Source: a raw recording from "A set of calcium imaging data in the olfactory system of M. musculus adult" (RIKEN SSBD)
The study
In vivo two-photon GCaMP imaging of the adult mouse olfactory system (sensory neuron cell bodies, their axon terminals in glomeruli, and mitral/tufted cells), made to compare activity during nasal airflow and during odors at several dilutions.

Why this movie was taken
It is one recording of many, from the odor series. A living, tracheotomized mouse expresses the calcium sensor GCaMP3 (brighter when calcium rises) in mitral/tufted cells; that the signal is from their dendrites in glomeruli is inferred. Odor: valeraldehyde 1:100 (dilution from the file name). Artificial sniffing, one cycle per 0.6 s (inferred). Stimulus times are not recorded; odor onset at about 55 s is inferred from signals in sampled trials of the series. Both panels show the same 509 x 509 µm field (1.99 µm per pixel). Left: fluorescence in gray, fixed contrast. Right: dF/F against the mean of 48-53 s; black no change, red +30%, yellow +80%, white +150% or more, blue -25%, cyan -50%. 88 frames, 0.429 s apart, from 39.9 to 77.3 s of an 81 s recording. A 3-frame running mean blurs timing, and single sniffs cannot be resolved; fast flicker or banding may be aliasing. Motion and bleaching are not corrected, and the detector offset is not subtracted.

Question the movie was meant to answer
Does mitral/tufted cell calcium change around the inferred odor time, and if so where, in which direction and for how long?

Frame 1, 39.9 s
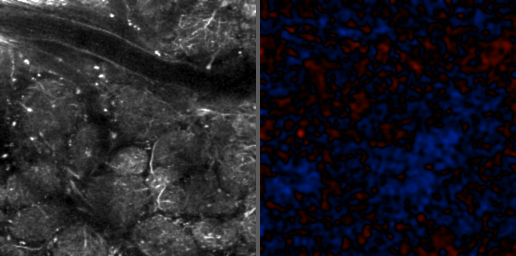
The movie looks onto the glomerular layer of a living mouse's olfactory bulb. The rounded territories packed below a large blood vessel are glomeruli, where mitral and tufted cells spread their dendritic tufts. GCaMP3 in these cells outlines the fine neuropil, a branching tuft above the vessel and a thick dendrite running between glomeruli. The vessel is dark because its blood carries no sensor.

From other work, sensory neurons sharing one odorant receptor converge on the same few glomeruli and release glutamate onto these tufts, while periglomerular and other interneurons inhibit them. Mitral/tufted calcium can therefore rise or fall, and airflow alone can drive some glomeruli. Valeraldehyde, an aldehyde, expected at about 55 s, will test which glomeruli are excited or suppressed, and for how long.

Now, well before the inferred odor, the bulb is near its resting state, with no strong activation anywhere. Most of the dF/F map is fine-grained noise, but neighbouring glomeruli right of centre and a patch at the lower left sit about 5-8% below their 48-53 s reference. Their tufts probably hold slightly less calcium now than they will then, a fluctuation in spontaneous or airflow-driven activity; the tissue sits in register with the reference, so sideways drift is an unlikely cause. This is not evidence of odor-evoked inhibition.

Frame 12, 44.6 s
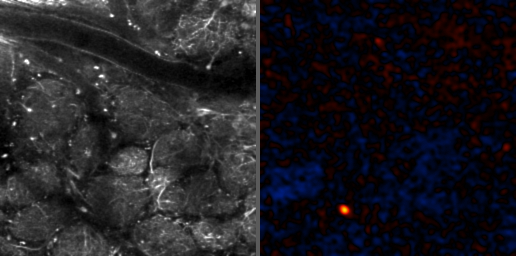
One small spot at the edge of the large glomerulus low in the field switches on by itself, well before the inferred odor. It appears faintly at 41.6 s, strengthens over about two seconds, and still holds at roughly +75-80% while the tissue around it stays near reference. Its size, about that of a cell body, and its place in the dim border between glomeruli suggest a superficial tufted cell loading with calcium, probably through spontaneous firing; external tufted cells, which lie in this layer, are known to burst spontaneously in slices (PMC5776129). A thick dendrite cut in cross-section is also possible. The dark baseline there exaggerates the percentage, but nearby structures hold still, so drift is a poor explanation.

The glomeruli flicker weakly. At 40.8 s the small bright central glomerulus rises by about 10% and parts of the bottom glomeruli by about 5%, then settle within a second, while the low patches fade and partly return. This confinement to glomeruli favours spontaneous or airflow-driven activity, possibly aliased, and shows that such shifts can reverse within about a second.

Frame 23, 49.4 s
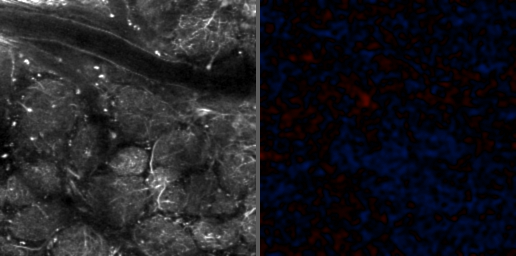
The cell at the edge of the large glomerulus is clearing its calcium and returning to rest, ending a self-started event before the inferred odor. Its signal holds near +75% until 45.5 s, falls to about half that by 46.8 s, is barely visible at 47.6 s and is gone by 49.4 s. Rise, plateau and fall together take about 6-7 s. That is longer than a single spike usually produces with GCaMP3, so the cell probably fired a sustained burst, after which pumps and exchangers removed the calcium. The smooth decay in one fixed place further argues against drift. A second, weaker spot near the right edge rises to about +20% at 45.1 s and is gone a second later, so this cell is not alone in firing spontaneously.

The surrounding glomeruli keep fluctuating by only about 3-5% and out of step: two low in the field rise at 45.5 s, and the lower-left patch goes from below to slightly above reference by 46.8 s, then dips again at 47.6 s. Such differences favour local activity, though aliased sniffing could contribute. None persists. Quietness from 48 s is partly built in, because the reference window has begun.

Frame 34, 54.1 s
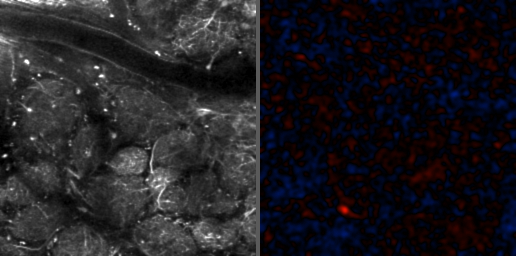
A single small structure in the border beside the large low glomerulus is loading with calcium at 54.1 s, just before the inferred odor, while no glomerulus shows strong activation. It rises to about +30% within about a second and is still climbing, and a faint tail curves away from it, as a dendrite leaving a cell body would. It is probably the superficial cell that was active at 41-47 s, because it sits in the same place, now starting another burst. If so, this is a cell that fires intermittently on its own, though the onset time is too uncertain to exclude a very early odor effect.

The glomeruli right of centre swing together by about 5%, slightly below reference at 49.4 s, above at 51.1 s and below again by 52.4 s. This shared swing weakens my earlier case for independent local activity: aliased sniff-driven input, common to many glomeruli, fits better here, and the tissue itself does not shift sideways. A faint patch remains raised at 54.1 s, within the range of this flicker.

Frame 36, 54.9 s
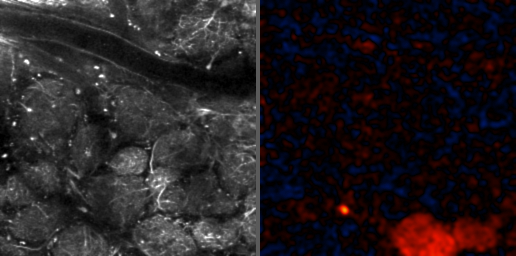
Two neighbouring glomeruli at the lower right switch on together, the first strong glomerular activation in the movie and very probably the start of the valeraldehyde response. Both rise faintly at 54.5 s; by 54.9 s the larger reaches roughly +20-25% and its neighbour about +15%. The rise fills each round territory while the tissue outlines stay in place, so tufts throughout the glomerulus are gaining calcium and drift is unlikely. Probably sensory axons carrying responsive receptors are releasing glutamate onto the mitral and tufted cells there, with calcium entering as the dendrites depolarize. Frame averaging may make the onset look earlier and more gradual than it was, and line-by-line scanning can shift the apparent order by up to one frame.

Most other glomeruli stay near reference, and the faint patch right of centre fades, confirming it as flicker. No clear suppression has appeared. The small border cell climbs to roughly +60-65%, having started before these glomeruli, which favours a separate, spontaneous burst, though odor input could now be adding to it.

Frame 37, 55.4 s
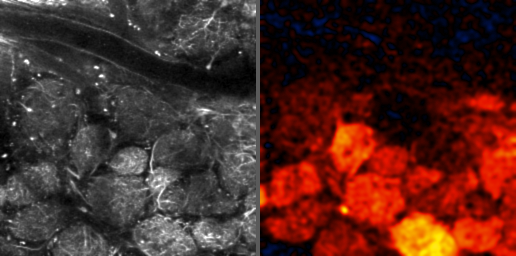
Valeraldehyde input now recruits most glomeruli in the lower half of the field within one frame. The first responder triples its signal to about +65-70%. The glomerulus left of centre jumps from reference to about +40%, just overtaking the early neighbour at the lower right, which more than doubles to about +35%. The large low glomerulus and those at the right edge reach roughly +30-35%. Thin processes in the borders also brighten, probably dendrites carrying the excitation out of the tufts.

At this fairly high concentration, the odor probably engages many receptor types. The earliest glomerulus may receive the most sensitive axons, though frame averaging leaves its lead uncertain.

The response is still selective: the large glomerulus beside the thick dendrite rises by only about 7%, the tuft above the vessel stays near reference, and of the large glomeruli just below the vessel the upper-left one rises only faintly while the one under the middle of the vessel does not respond. Sharp glomerular borders argue against drift. No clear suppression appears. The border cell climbs on to about +80%, continuing its earlier rise.

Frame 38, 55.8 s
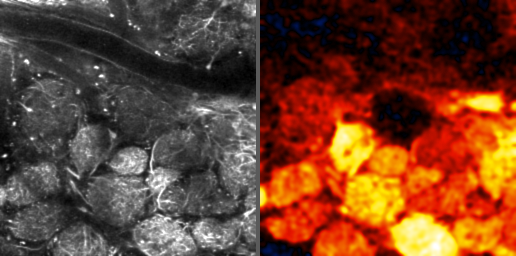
Valeraldehyde excitation is still building steeply, and the late glomeruli now join in. The first responder reaches roughly +120%, the glomerulus left of centre about +90%, and the large low glomerulus and those at the right edge about +70-80%. The glomerulus right of centre, still near reference a frame ago, rises to about +30%, so its axons are probably less sensitive to this odor. Calcium also surges past +100% in a flattened strip under the vessel, probably dendrites or a glomerulus seen at its edge, though its dim baseline inflates the percentage.

One large glomerulus just below the middle of the vessel stays at reference, sharply outlined by active neighbours. Its receptor probably does not detect valeraldehyde, or inhibition cancels weak input; scattered dips are too small to show suppression. Its silence also means little out-of-focus light spreads there. The tuft above the vessel remains quiet too.

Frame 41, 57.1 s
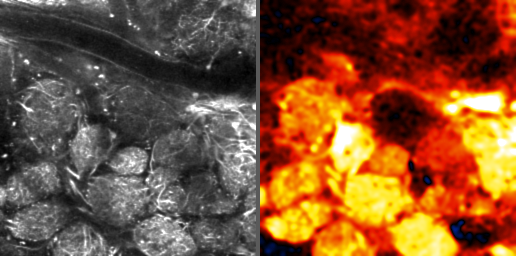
The bulb's response now splits: most glomeruli stay strongly excited, but two compartments abruptly lose their calcium while the odor response continues around them. The early neighbour of the first responder and a small glomerulus right of centre reach roughly +60% at 56.2 s, then fall within a second to near reference, with patches below it. The thick dendrite beside the small glomerulus dims with it, suggesting that the same mitral or tufted cells are shutting down. Adjacent glomeruli stay bright within fixed borders, so tissue movement is unlikely. Periglomerular or other interneurons, recruited by the odor, probably inhibit these cells after brief excitation; a sudden loss of their sensory input is the main alternative.

The first responder peaks near or beyond +150%, the top of the scale, at 56.2 s and slips back to about +100%. The small bright central glomerulus also eases, from about +80% to +60%. The large upper-left glomerulus, only weakly active at 55.8 s, climbs to about +55%, and the lower-left ones rise on to +65-80%, perhaps through less sensitive axons. The silent glomerulus below the vessel stays near reference.

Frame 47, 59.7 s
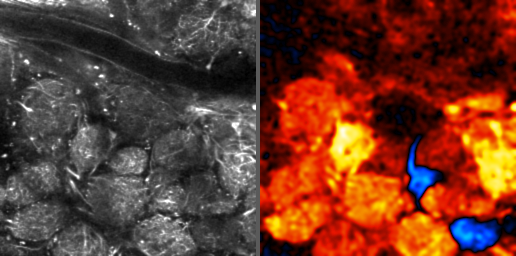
The two compartments that lost calcium now stay well below their pre-odor level, showing sustained suppression beside glomeruli that remain excited. The small glomerulus right of centre and the first responder's early neighbour cross below reference by 57.5 s, and the curved dendrite follows by 58.0 s. The two glomeruli reach roughly -25 to -30% by 58.4 s, deepen slightly to -30 to -35% and then hold; the dendrite reads about -20%, probably an underestimate because bright neighbours blur into it. The matching fall in tuft and dendrite supports silencing of the same mitral or tufted cells. Odorants suppress ongoing activity in roughly a third of mitral/tufted cells in earlier reports (cited in PMC6597857). Interneuron inhibition is the likely cause, stopping ongoing firing while pumps and exchangers clear calcium. The reference may also include airflow-driven activity, which supports resting glomerular signals in awake mice (PMC13116878), so its withdrawal, or an after-hyperpolarization, could contribute.

Excited glomeruli decline at different rates. The first responder and large low glomerulus fall to about +55% and the small bright central one to about +20%, while the one left of centre and those at the right edge stay near +90%. This could reflect receptor adaptation, local inhibition or waning odor. The silent glomerulus stays near reference.

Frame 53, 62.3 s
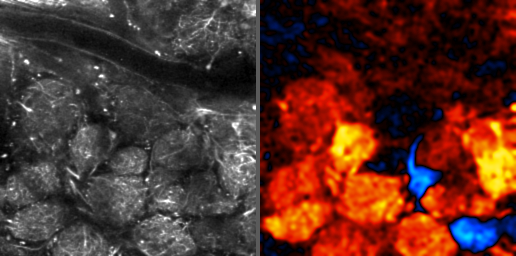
Valeraldehyde excitation is slowly relaxing at different rates while suppression holds, so the two opposite responses outlast the onset together. The right-edge glomeruli ease only slightly, to about +80%, and the glomerulus left of centre falls from about +90% to +65-70%. The border cell cleared a similar signal in about 2-3 s before the odor, so these tufts probably still receive input and admit calcium rather than merely clearing it slowly. The flattened strip under the vessel falls faster, from about +60% to near reference, mostly by 61.0 s.

The two suppressed compartments hold at about -35%, and suppression of about -10% spreads from the lower-right one toward the field edge from about 61.0 s. This plateau suggests that inhibition or loss of baseline drive persists, perhaps with firing nearly stopped.

The small bright central glomerulus now returns to reference after its brief excitation, well ahead of its neighbours, so its drive ended early or is being cancelled by inhibition. The silent glomerulus stays at reference. The faint, diffuse rise across the vessel region fades toward its starting level, not clearly below it, so bleaching is not evident.

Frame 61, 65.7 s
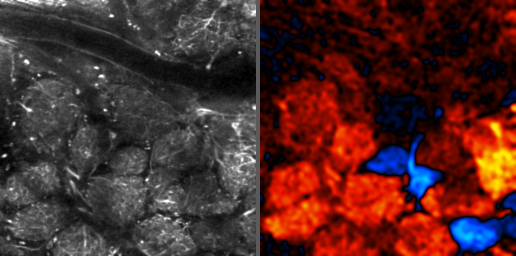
The small bright central glomerulus now moves from brief excitation into clear suppression, a third compartment to do so, but several seconds later than the other two. Its calcium drops below reference across the whole round territory between 62.7 and 64.4 s, then deepens only slightly to about -20%. Because the loss stops sharply at its border while adjoining glomeruli stay excited, bleaching or a focus change is an unlikely main cause. Probably its excitatory input weakened early, leaving slower or longer-lasting inhibition to dominate its mitral and tufted cells; loss of airflow-driven firing could give the same result.

The glomerulus left of centre loses about half its signal, easing steadily from about +65-70% to +30%. Those at the right edge still hold near +70%. Adaptation or local inhibition therefore probably differs between glomeruli, although persistent firing after odor offset cannot be excluded. The two earlier suppressed compartments stay near -35%, with no rebound.

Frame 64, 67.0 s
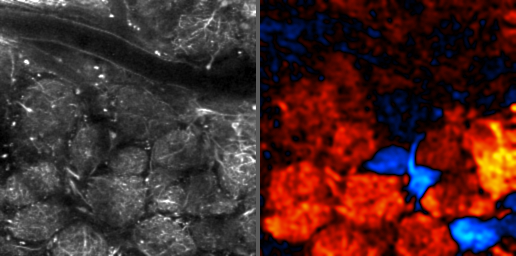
Excitation is now withdrawing mainly from the glomerulus left of centre, while the other glomeruli and all three suppressed compartments largely hold. It slips from about +30% to +20%, whereas the large upper-left one, among the last to respond, hardly changes at about +15%. The decline is gradual, with no sharp step, so calcium probably follows slowly weakening drive to these tufts rather than an abrupt odor offset. Tissue around the vessel stays within a few percent of reference, so a general loss of brightness does not explain it.

The right-edge glomeruli still sit near +65%, over ten seconds after onset, and the large low glomerulus near +30%. Their mitral and tufted cells probably still receive input or keep firing. The suppressed compartments remain at about -20% (central) and -35 to -40% without rebound, so their inhibition or loss of baseline drive continues. The silent glomerulus is only about 3% below reference, too weak to call suppression.

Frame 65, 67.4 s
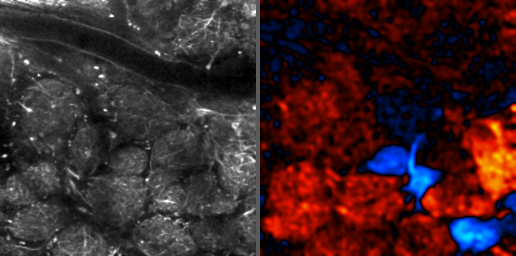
Excitation now drops together in several glomeruli, the first fairly abrupt shared fall since onset. Within one frame the glomerulus left of centre goes from about +20% to +8%, the large low glomerulus from about +30% to +17%, and those along the bottom, the first responder included, lose about half their signal. The silent glomerulus and the tissue around the vessel hardly change, so a general brightness or focus shift is unlikely. Sensory drive to these mitral and tufted cells has probably stepped down, letting pumps and exchangers clear calcium. This could be the start of odor offset, but one frame cannot rule out an aliased sniff fluctuation.

The fall is uneven: one of the lower-left glomeruli loses only a few percent, and the right-edge ones lose about 10 points but remain the most active, near +50-55%, perhaps through stronger input or persistent firing. The three suppressed compartments show no rebound, and the small central one and the curved dendrite deepen slightly. Their inhibition or missing baseline drive thus has not lifted as excitation weakens next door.

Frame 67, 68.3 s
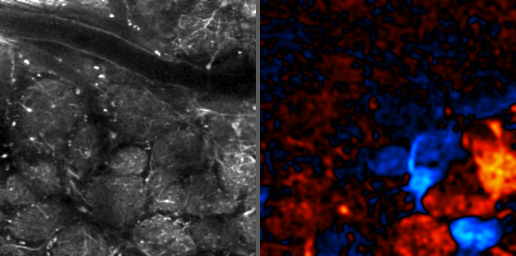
The valeraldehyde response is now breaking up glomerulus by glomerulus, with calcium falling in many, rising in a few and little changed in others. The large low glomerulus loses its remaining excitation and reaches reference, and the left-side glomeruli fall to about +10% or less. The fall continues over successive frames, so it is less likely to be a single aliased sniff, and odor offset becomes more probable.

The large glomerulus beside the curved dendrite drops from near reference to about -12%, faintly at 67.8 s and clearly by 68.3 s. Its mitral and tufted cells probably lose excitatory drive while inhibition persists, or enter an after-hyperpolarization. The small glomerulus with its dendrite also deepens slightly, to about -40%.

Meanwhile the first responder turns upward again, from about +10% to +20%, perhaps a rebound or off-response, and the small central one recovers slightly from suppression. These opposite changes rule out a general brightness shift, though later frames must show whether they last. The right-edge territory also divides: its main body holds near +55%, while a strip at the field edge falls to about +15%, so two groups of tufts, perhaps two glomeruli, lie there. The border cell brightens again, to about +60%.

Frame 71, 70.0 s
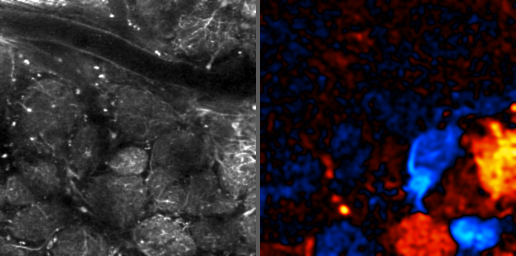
After most excitation has collapsed, probably through odor offset, the bulb's glomeruli part ways, and some are excited anew. The strip at the right field edge surges from about +15% at 68.3 s to about +75%, while the main body beside it only regains about +65%. Slow clearance cannot explain that rise; disinhibition or a true off-response could, and neurons around glomeruli are known to fire at odor offset (PMC3578271). The first responder keeps its own smaller gain at about +30%.

One suppressed compartment is released: the small bright central glomerulus returns from about -15% to reference between 68.3 and 69.1 s, then sits faintly above it. Its neighbours, including the large low glomerulus, have just quieted, so the interneurons they drive may have stopped inhibiting it; returning airflow-driven firing could do the same. The small glomerulus with its curved dendrite stays suppressed, near -43% and -30%, the lower-right one holds near -36%, and the large one beside the dendrite sinks to nearly -20%, so their suppression probably has a different source or slower recovery. The bottom glomerulus left of the first responder also dips to about -8%, and left-side glomeruli drift to or slightly below reference. The probable border cell strengthens to about +110%, perhaps another intrinsic burst.

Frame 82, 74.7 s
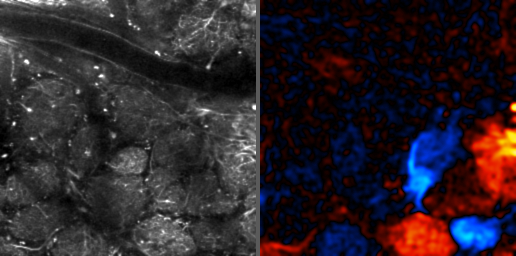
After the odor response has mostly ended, the bulb is slowly relaxing, but unevenly. The main body of the right-edge territory fades from about +65% to +30%, while the strip at the field edge, which surged after the collapse, peaks near +85% and still holds at about +70%. Such different time courses side by side suggest separate tufts or glomeruli, one losing its drive and one sustaining a late excitation.

The small glomerulus, at about -42%, and the lower-right one, at about -35%, stay suppressed together with the curved dendrite, at about -30%. The large glomerulus beside the dendrite recovers only slightly, so release from inhibition or return of baseline drive is still local. The first responder dips to about +20%, then climbs to +35%, which favours renewed, sustained activity over a brief rebound. A long dendrite curving around the lower-left glomerulus also gains calcium gradually, by about 15-20%, so the late excitation reaches more than one place.

The probable border cell peaks near +115% at 70.4 s, stays bright until 72.6 s, then falls to about +20% by 74.7 s. Its roughly six-second event resembles its first pre-odor burst in length, though it is larger and decays more slowly, supporting intermittent firing without proving that it is intrinsic.

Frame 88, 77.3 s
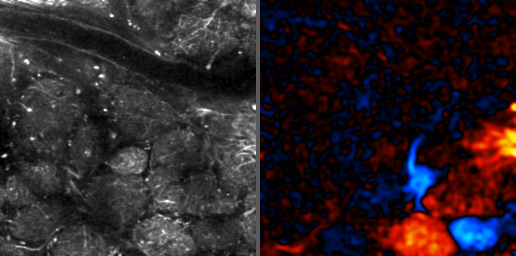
The large glomerulus beside the curved dendrite is now released from suppression, while the dendrite and the small glomerulus stay silenced. Its calcium climbs gradually across the whole territory, from about -14% to reference by 77.3 s, so excitatory drive has probably returned or inhibition has lifted. The dendrite stays near -25 to -30% and now stands out alone, joined to the small glomerulus at nearly -40%. This strengthens the earlier idea that both belong to the same mitral or tufted cells, and argues against drift or bleaching.

Those cells and the lower-right glomerulus have now been suppressed for about 20 s, probably through lasting inhibition or lost baseline drive. At the right edge, the main body falls from about +30% to +15%, while the strip at the field edge stays near +70%, as if only some tufts still receive input or fire. The first responder's late excitation keeps growing, to about +40%. Valeraldehyde thus probably leaves opposite, glomerulus-specific aftereffects that outlast most of the response.

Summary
Mitral and tufted cells spread dendritic tufts in glomeruli, where receptor-specific sensory axons excite them and interneurons inhibit them. GCaMP3 reports the resulting calcium. Before the inferred odor, glomeruli only flickered by a few percent, while one small border cell had a burst-like event at about 41-47 s and began another at 53 s.

Two lower-right glomeruli switched on at 54.5-54.9 s, and most others in the lower field followed by 56 s. The first responder peaked near or beyond +150%. By 58-59 s, its early neighbour and a small glomerulus with a curved dendrite had reversed, settling near -35%, probably through interneuron inhibition or lost baseline drive. The small bright central glomerulus followed by 64 s.

Excitation eased unevenly and fell faster around 67-68 s, probably at odor offset. The central glomerulus recovered by 69 s, and a large one suppressed at 68 s recovered by 77 s. A strip at the right field edge fell to about +15% at 68.3 s, then surged to +75-85%. At the end, the first two stayed suppressed, that strip stayed active, and the first responder had risen again to about +40%.

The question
Yes: calcium changes strongly just after the inferred odor time, in both directions and glomerulus by glomerulus. Frames at 54.9-56.2 s show excitation spreading through most glomeruli below the vessel; one beneath the vessel and the tuft above it show little. Most excitation lasts about 12-14 s. Frames at 57.5-59.7 s show suppression starting; two compartments remain suppressed for about 20 s, to the end. From 68.3 s, two places are excited anew and remain so at 77.3 s.

Two other valeraldehyde trials of the same field repeat nearly the same map: the same two early suppressed compartments, the same silent glomerulus, a fall at 67-68 s and the same late surge. The lead of the first responder shrinks to 0.1 s or less there, and the central glomerulus is suppressed less. Place and direction are therefore clear and reproducible, but the answer is partial: stimulus times are unrecorded, late responses outlast the movie, and without an odor-free trial valeraldehyde is only the probable cause.

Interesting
1. The edge strip and the first responder are excited a second time just as most of the response collapses. The strip's surge and the first responder's upturn recur in both other trials, so an off-response or disinhibition is likely; neurons around glomeruli with true offset responses are known (PMC3578271). Varying the odor duration would show whether the surge follows offset.

2. The curved dendrite, visible before odor, darkens with its small glomerulus and stays dark. Its cells probably had high tonic activity that the odor silenced. The shared loss is very clear and recurs in the other trials; the mechanism is not clear. Stopping airflow would test lost baseline drive; local GABA-receptor block or whole-cell recording would test inhibition.

3. The border cell's roughly six-second events at about 41-47 s and 68-75 s, with another starting at 53 s, suggest slow intermittent firing. External tufted cells burst spontaneously (PMC5776129), but in the other two trials events come at similar times, with the late one again starting near 68 s. They may thus be locked to the trial or to odor offset rather than purely intrinsic. Long odor-free recordings, local glutamate-receptor block and a z-stack would test timing, intrinsic firing and identity.

